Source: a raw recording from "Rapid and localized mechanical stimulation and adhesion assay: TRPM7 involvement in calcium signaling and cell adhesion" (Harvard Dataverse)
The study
The authors vibrate the soft gel beside human umbilical vein endothelial cells (HUVECs) with a glass probe and record intracellular calcium. One series varies the gel coating to alter adhesion; another compares TRPM7 siRNA with non-targeting siRNA.

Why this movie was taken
It is one of many recordings in the coating series, not selected for what it shows. The 20 kPa polyacrylamide gel had 5% of the normal fibronectin and no crosslinker (condition read from the label FN); no siRNA; 37 C. Left: DIC. Right: same field, YPet/ECFP ratio of the Cameleon FRET sensor (higher = more calcium), log scale: blue <=1.5, cyan 2.0, green 2.7, yellow 3.7, red >=5. Brightness follows sensor fluorescence; colour in dim areas is unreliable. 40x widefield; pixel size unrecorded (about 0.4 µm, inferred). There are 27 unevenly spaced frames over 467 s: frames 1-5 every 30 s (0-120 s), a pause, frames 6-23 every 5-10 s (190-347 s), then every 30 s. The stimulus (about 207 Hz, probe set about 6 µm from the cell edge, then lifted) falls in the unfilmed gap between frames 5 and 6; probe position was not logged. Channels smoothed, background-subtracted and aligned; no bleach or drift correction.

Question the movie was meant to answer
Does the calcium ratio differ before and after the vibration on this coating, and if so where, by how much and for how long?

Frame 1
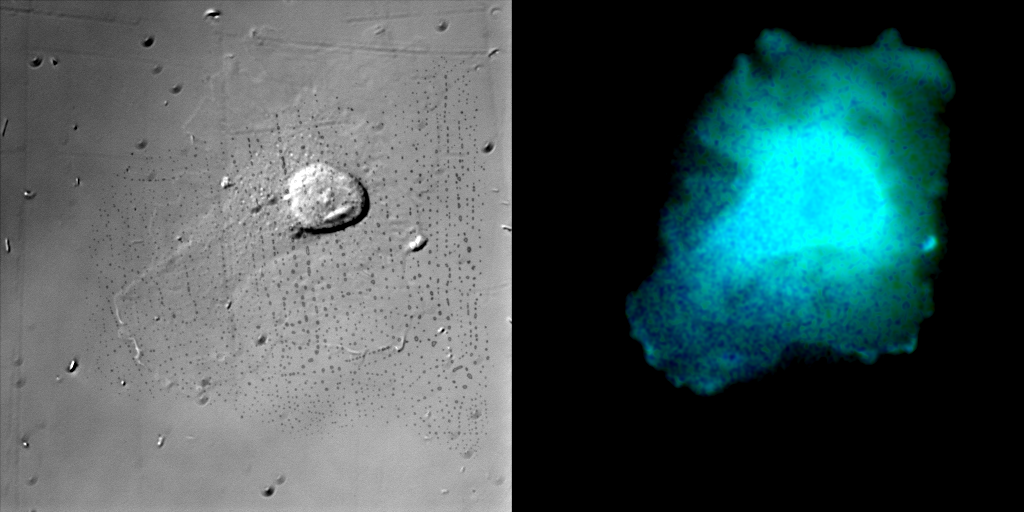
This is a single endothelial cell from the umbilical vein lining, a cell type that in the vessel reads flow and stretch through its membrane, cytoskeleton and integrin adhesions. At rest, pumps in the plasma membrane and endoplasmic reticulum keep cytosolic calcium near 100 nM, far below the levels outside the cell and in the stores. Opening a mechanosensitive channel (TRPM7 is the study's candidate) or releasing the stores would raise it within seconds. Cameleon reports this because calcium-bound calmodulin folds onto its partner peptide, bringing ECFP and YPet closer. The experiment asks whether gel vibration reaches that machinery when fibronectin is sparse and not crosslinked, so that integrin anchorage is probably weakened.

Even on this coating the cell has attached and flattened: a thin lamella with lobed, ruffled margins surrounds a raised nuclear region, with no neighbour in contact. Calcium looks low and fairly even, with a ratio near 2 through the well-labelled centre and no hot spot. The centre is bright because the cell is thick there and holds more sensor. The apparently lower ratio in one peripheral lobe, and higher one along the opposite flank, lie in dim lamella and may not be real gradients. One frame cannot show whether this baseline is steady.

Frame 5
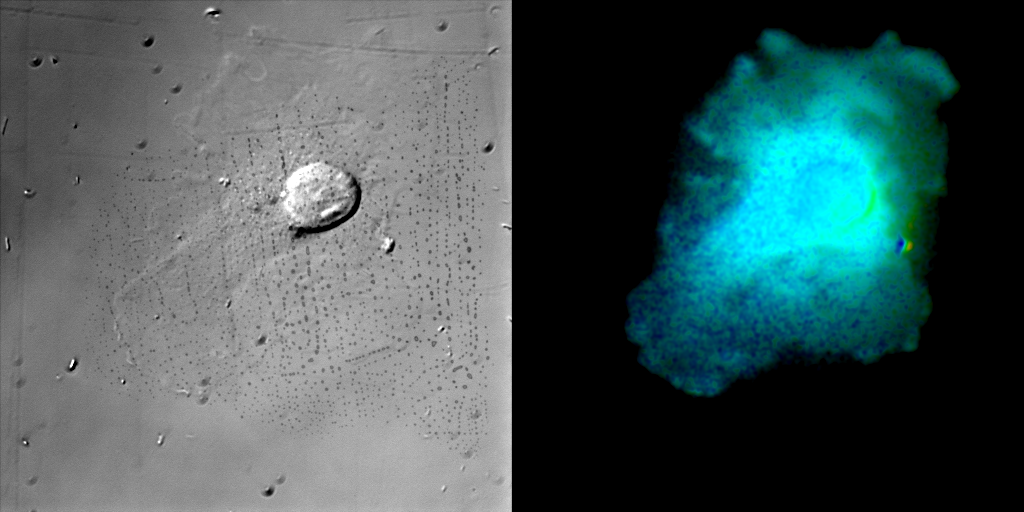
Calcium stays at rest across the cell body: the ratio near the nucleus holds at about 2 from exposure to exposure, with no spike, spreading wave or drift, and the low-reading peripheral lobe stays at about 1.9. This is the fifth frame, so the true time is 120 s, the last point before vibration.

The cell is mechanically active, though. Ruffles along its lower margins flatten, and the flank opposite the low-reading lobe begins to withdraw, its margin drawing in by about 4-6 µm. A small knob on that flank creeps toward the nucleus by about 2 µm per interval. It fluoresces at the cell's own ratio, so it is probably a piece of cytoplasm or membrane rather than foreign debris. Its pace, 3-4 µm per minute, lies within actin retrograde flow measured in other cells, which reaches 2.5 in the lamellum and 7 in the lamellipodium (PMC2535565). In the last interval the knob jumps roughly 6 µm, too fast for that flow, and the flank-side edge of the nuclear region shifts about 3 µm the same way, while debris away from the cell moves less than 1 µm. I suspect a local contraction or slip of weakly anchored cytoskeleton, though an approaching probe could also push the cell.

The high-ratio crescent at the nuclear edge and the paired low and high spots on the knob probably reflect movement between the two exposures, not calcium entry.

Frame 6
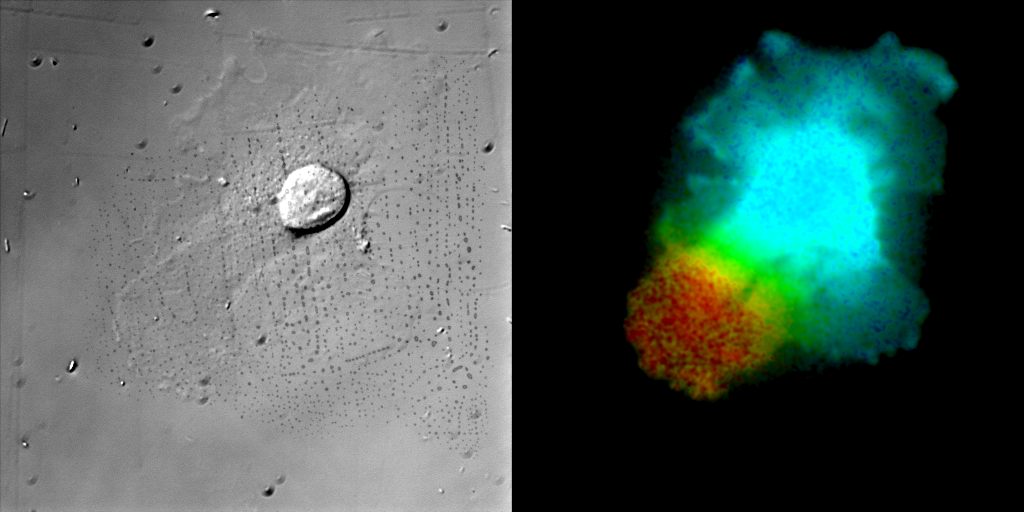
Calcium has risen steeply in one peripheral lobe while the nuclear region and far side of the cell stay at rest. This is the sixth frame, truly 190 s and the first after the vibration. The lobe has gone from a ratio of about 1.9 to roughly 4.4. The ratio falls through a graded border to about 2 beside the nucleus. The lobe's outline barely moves and the rise spans its whole width, so motion or dim-edge noise cannot explain it.

Calcium probably entered through the lobe's membrane, was released from its endoplasmic reticulum, or both. In HUVECs vibrated through similar gels, chelating outside calcium abolished the response in most cells, and blocking the store-release pathway left mainly local rises near the probe (PMC3203865). A confined rise like this one may therefore be entry with little amplification by stores. Diffusion should blur such a border, so the rise is either recent or sustained by a local source, with buffers and pumps limiting its spread. The timing fits the stimulus, but without the probe position or a control, a spontaneous event remains possible.

The opposite flank has retracted further during the gap. Its thick cytoplasm has pulled back by about 8 µm and its thin margin by about 3 µm, carrying the flank knob some 10 µm inward against the cell body, and the raised nuclear region has become narrower and rounder. This flank shows no calcium rise. The nuclear crescent and paired spots have vanished, supporting their reading as motion artefacts.

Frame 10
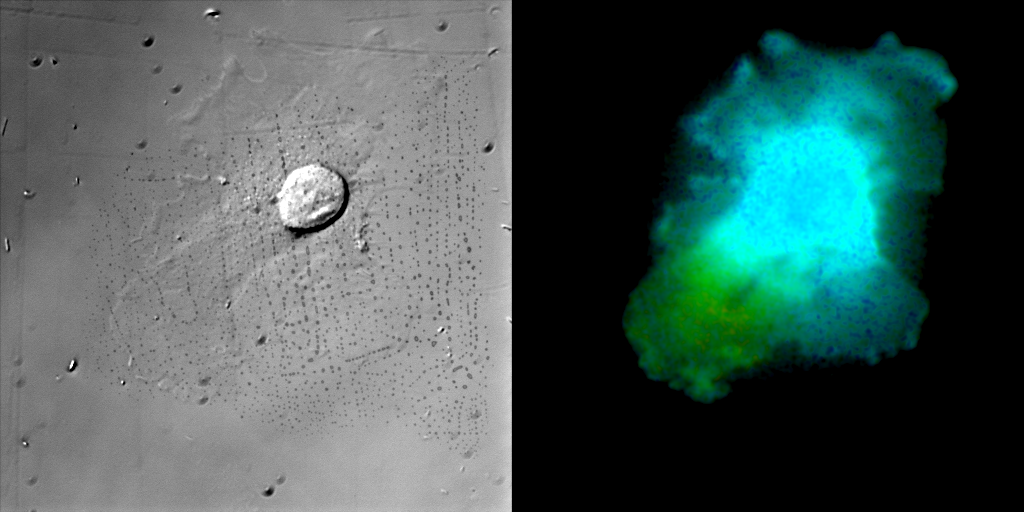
The lobe is now clearing its calcium, and at first some of it spreads into the neighbouring cytoplasm. Over four exposures, truly 27 s, its ratio falls from roughly 4.4 to about 2.6, still above rest, with the excess halving in about 15 s. Five seconds in, the lobe's inner half has begun to fall while its outer rim stays high, and the cytoplasm just beyond the border rises slightly, by about 0.1, along both the lower lamella and the near flank. Then the rim falls too and ends lower than the lobe's middle, and the border cytoplasm falls with it.

Calcium entry or release has evidently dropped below removal, so a brief, waning source now fits better than a strong sustained one. The matched early fall on the inner side and rise just beyond it fit diffusion into the cell body. The rise in the border fades within another 5-10 s, so removal soon wins. Plasma membrane and endoplasmic reticulum pumps probably do most of the clearing, helped by the thin lamella's large membrane area for its volume. The nuclear region never rises, so no regenerative store-release wave is visible.

The lobe recovers without large retraction, and the nucleus and flank knob have nearly stopped, so the earlier contraction or push seems over.

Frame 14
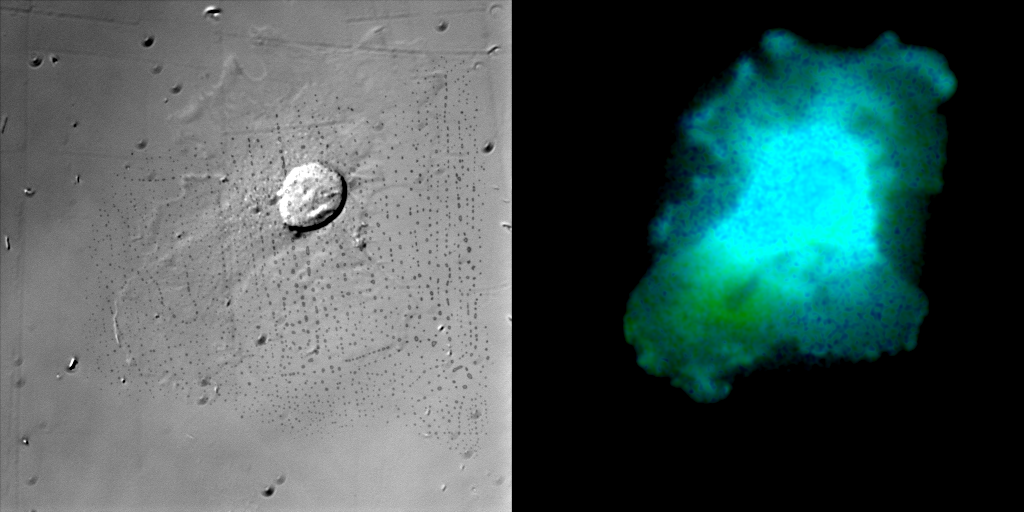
The lobe continues to clear its calcium, now more slowly and from the outside in. Over four more exposures, truly 40 s, most of it falls from a ratio of about 2.6 to 2.1-2.3. The outer part falls furthest, leaving a shrinking patch near 2.5 in the lobe's inner middle. This slowing is what pumps would produce as their substrate runs down. The thin rim probably empties sooner because it has more membrane per volume, while thicker cytoplasm further in holds more calcium, though weak residual release there would look similar. The nuclear region still shows no rise beyond its usual flicker, so the lobe's calcium is being removed or diluted rather than passed on as a wave.

The lobe's edge remodels as calcium falls. A narrow ruffle sharpens at its outer margin, and the lower margin beside its tip draws in by a few micrometres, leaving the tip as a small knob. Calcium could have primed this, but another ruffle sharpens on the flank between lobe and nucleus, where the ratio had reached only about 2.2 and is already back near 2. A strong rise is therefore not needed for ruffling, though that spot was not wholly untouched. The nucleus and flank knob stay nearly still.

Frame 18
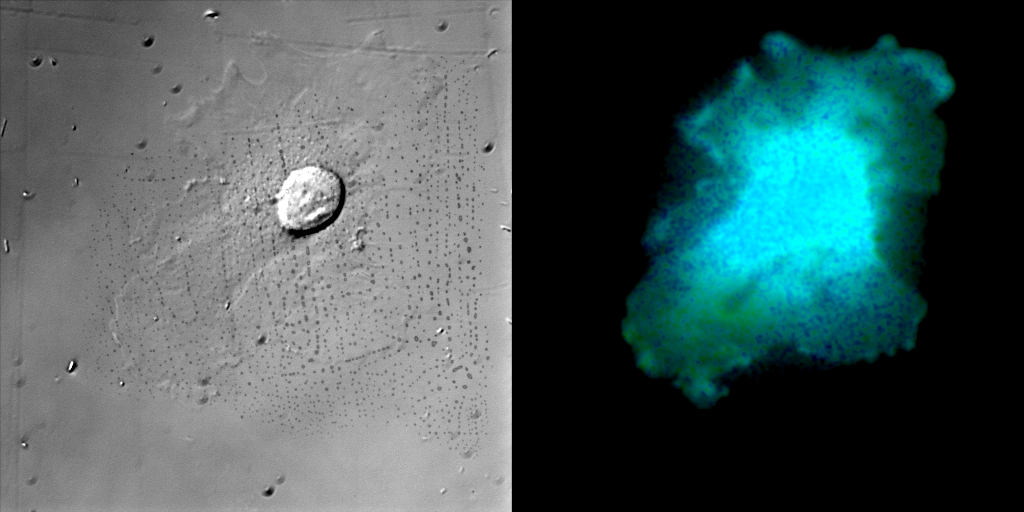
The lobe has nearly finished clearing its calcium, on a slow tail. The patch in its inner middle holds near 2.5 for about two exposures, then fades to roughly 2.2-2.3 by the eighteenth frame, truly about 300 s. Part of the final drop is not local: the nuclear region also dips slightly below 2, probably through flicker or bleaching. Still, the difference between lobe and nucleus shrinks without vanishing, so a small local excess probably remains about 110 s after the rise was first seen.

Such a tail fits pumps slowing near rest and calcium coming off buffers, including the sensor; a weak residual leak could look the same. With no second rise, renewed entry or release at the earlier strength is unlikely.

The lobe's outer ruffle softens and the upper-flank ruffle shortens into a beaded remnant, while a narrow fold appears beside that flank. Actin therefore keeps remodelling in lobe and resting flank alike, without clear dependence on calcium. The margins hold their position, so the weak coating still supports spreading.

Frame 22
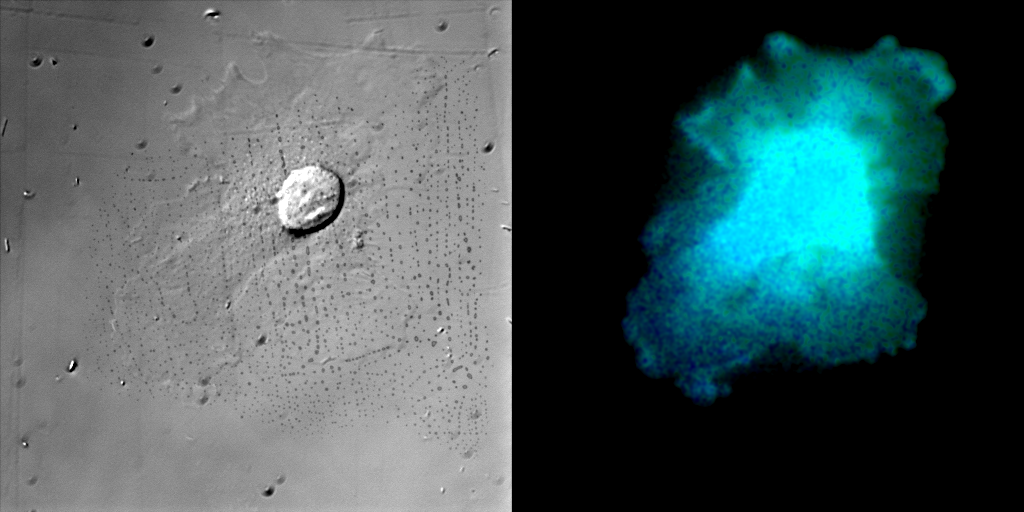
The lobe now loses the last of its calcium excess and rejoins the resting cell. In the nineteenth and twentieth frames most of it reads only 2.0-2.1, with 2.2-2.35 left in the inner-middle patch, but its own rest is about 1.9, so this is still a real excess. Over the next two exposures its ratio falls to about 1.9, the outer part first and the inner middle last. By the twenty-second frame, truly 337 s, no clear local elevation remains, so the response lasted at least about 130-150 s from when it was first seen. The nuclear region stays near 2, so this last decline is local, as continued pumping would produce. A slight rise in the nineteenth frame was shared with the cell body and is probably flicker.

The lobe's outer part reads below the nucleus, as it did before vibration, so most of that difference is a standing one. It is also about 0.06 below its own earlier reading. Pumps still activated by calmodulin could cause such an undershoot, but the dip is so small and the signal so dim that this is uncertain.

Ruffles on the lobe and upper flank continue to flatten, while the fold beside that flank persists. The nucleus and margins hold still, so recovery needs no large retraction or detachment.

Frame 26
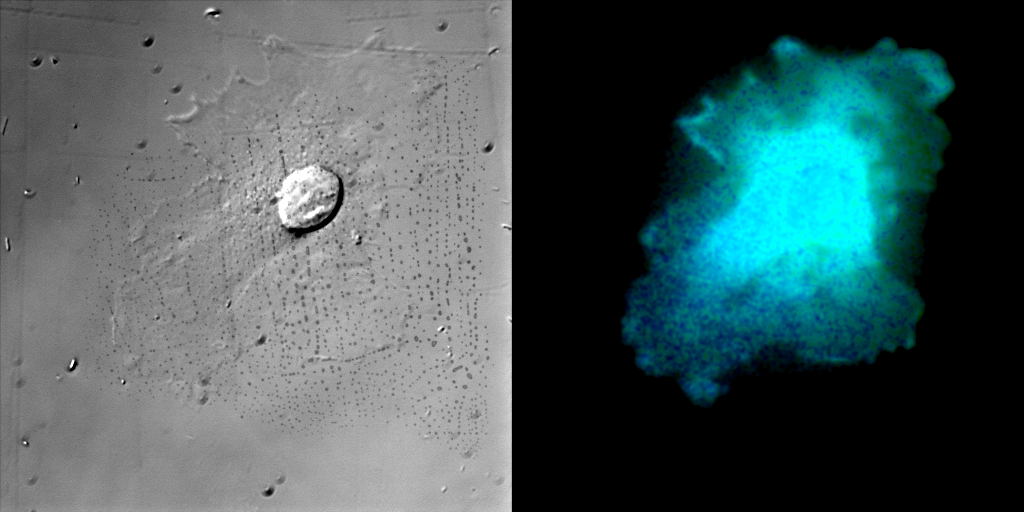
The cell holds calcium at rest throughout, so the recovered lobe has returned to a steady balance between slow leak and pumping. For about 100 s, up to the twenty-sixth frame, truly 437 s, the lobe stays near a ratio of 1.9, its reading before vibration, with no second rise. A faint rise beside the nucleus in the twenty-fifth frame, of 1-2%, is gone in the next and is close to ordinary flicker. The response therefore looks like a single local transient. The lobe still reads slightly below the nucleus, as it did before vibration, so this is a standing difference, perhaps a bias of its dim signal. The small extra dip at its rim shrinks over this interval, too faint to tell a fading pump undershoot from noise.

The upper flank, which never showed the calcium rise, remodels most. Its blurred fold sharpens into a raised, angular ruffle, while neighbouring points of that margin draw inward by a few micrometres. Local actin assembly and contraction, or loosening on weak adhesions, probably drive this without a detectable calcium change. The nucleus stays still.

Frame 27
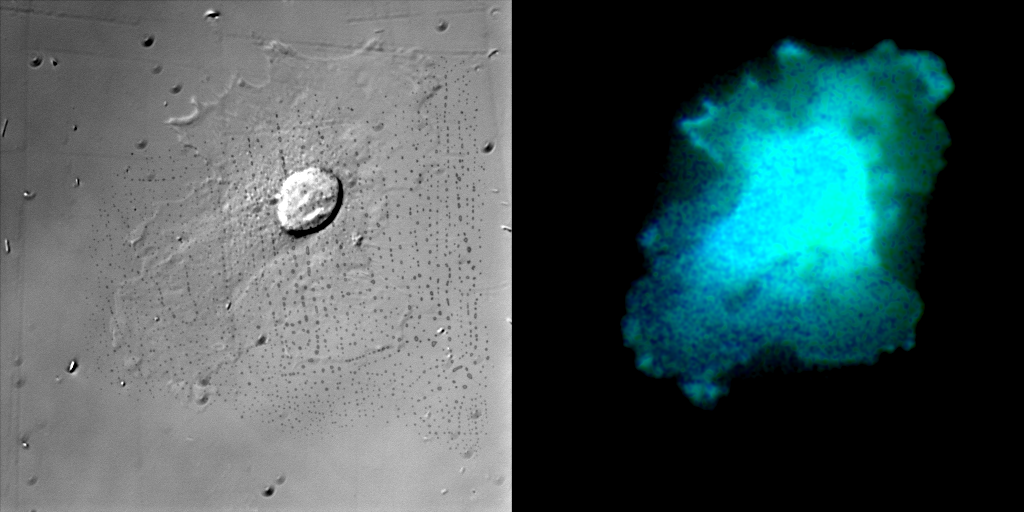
The cell ends the recording near resting calcium, with no renewed transient in the lobe that responded. In the twenty-seventh and last frame, the ratio beside the nucleus edges just above 2 and much of the cell shifts faintly the same way, by about 1%. This is close to earlier flicker, and no later frame can show whether it lasts. The responding lobe reads about 1.9, as before vibration, so influx and removal remain roughly balanced there.

The upper-flank ruffle keeps its angular shape while the margin beside it goes on drawing inward by about 1 µm, so actin is still remodelling there without a calcium rise. The nucleus and other margins barely move, and the cell stays spread on its sparse fibronectin.

Overall, the calcium-reporting ratio rose a little over twofold in one lobe across the stimulus gap and took at least about 130-150 s to recover, while the nuclear region stayed near rest. The sensor is uncalibrated, so the rise in calcium itself is unknown, and the true peak may have fallen within the gap. Local mechanical activation is plausible, but this movie cannot separate entry from store release, identify TRPM7, or exclude a spontaneous event.

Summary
An endothelial cell keeps cytosolic calcium low by pumping it out and into the endoplasmic reticulum. Membrane channels or store release can raise it within seconds. This isolated HUVEC stayed spread on sparse, uncrosslinked fibronectin and held a steady resting ratio, near 2 at the nucleus and 1.9 in one peripheral lobe, from 0 to 120 s. Late in that period and across the stimulus gap, the flank opposite this lobe retracted toward the nucleus, carrying a sensor-filled knob with it.

At 190 s, the first exposure after vibration, the lobe read about 4.4, with a graded border and a nuclear region still near 2. Within 5-10 s a little calcium spread just beyond the border. The lobe cleared quickly at first, its excess halving in about 15 s, and then slowly: about 2.6 after 27 s, mostly 2.1-2.3 by 257 s with a patch near 2.5, and no clear excess by about 335-340 s. Pumps, buffering and dilution probably did this. No wave crossed the cell and no second transient followed through 467 s. The sensor is uncalibrated, so the ratio a little more than doubled, not necessarily calcium itself.

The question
The movie answers this partly. The ratio differs clearly across the stimulus gap: frames 1-5 show the lobe at about 1.9, and frame 6 shows it at about 4.4, a rise of about 2.3-fold. The rise is confined to that lobe and its border; the nuclear region and the opposite side stay near rest. Frames 7-22 show recovery, at least about 130-150 s after the rise was first seen, and frames 23-27 show no return. Onset and true peak are unknown because the gap was not filmed. Of four other vibrated cells in the series, one on full fibronectin showed a similarly confined rise across its gap (about 1.9 to 4.5), one on this coating a weaker local rise (1.7 to 2.1), and one on this coating and one on uncoated gel no clear local rise; none showed a local transient before vibration. This supports a link to the stimulus. Without a logged probe position or an unstimulated control it does not prove that vibration was the cause, and so few cells cannot show what the coating contributes.

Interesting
First, the lobe behaved almost as a separate calcium compartment. Strong buffering and pumping, or a local source that failed to recruit stores elsewhere, could confine the rise. Earlier work on vibrated HUVECs favours the second: responses needed outside calcium, and blocking the store-release pathway made them mainly local (PMC3203865). I am confident of the confinement, not its cause. Faster imaging with the probe position logged, in calcium-free medium or after store depletion, would separate these.

Second, the lobe's inner middle cleared last. Thicker cytoplasm, local endoplasmic reticulum or residual release could explain this. I am moderately sure of the pattern, since dim rims read poorly. An endoplasmic reticulum marker and calcium sensor, with a SERCA inhibitor, would test it.

Third, the flank opposite the lobe began to retract before vibration and withdrew most during the gap, and a ruffle later grew on the upper flank; neither place showed a calcium rise. The movements are clear; contraction, probe contact or weak adhesion are guesses. Imaging actin and gel beads during probe approach, with sham trials and a myosin inhibitor, could tell whether mechanical loading began early and whether the ruffling is calcium-independent.

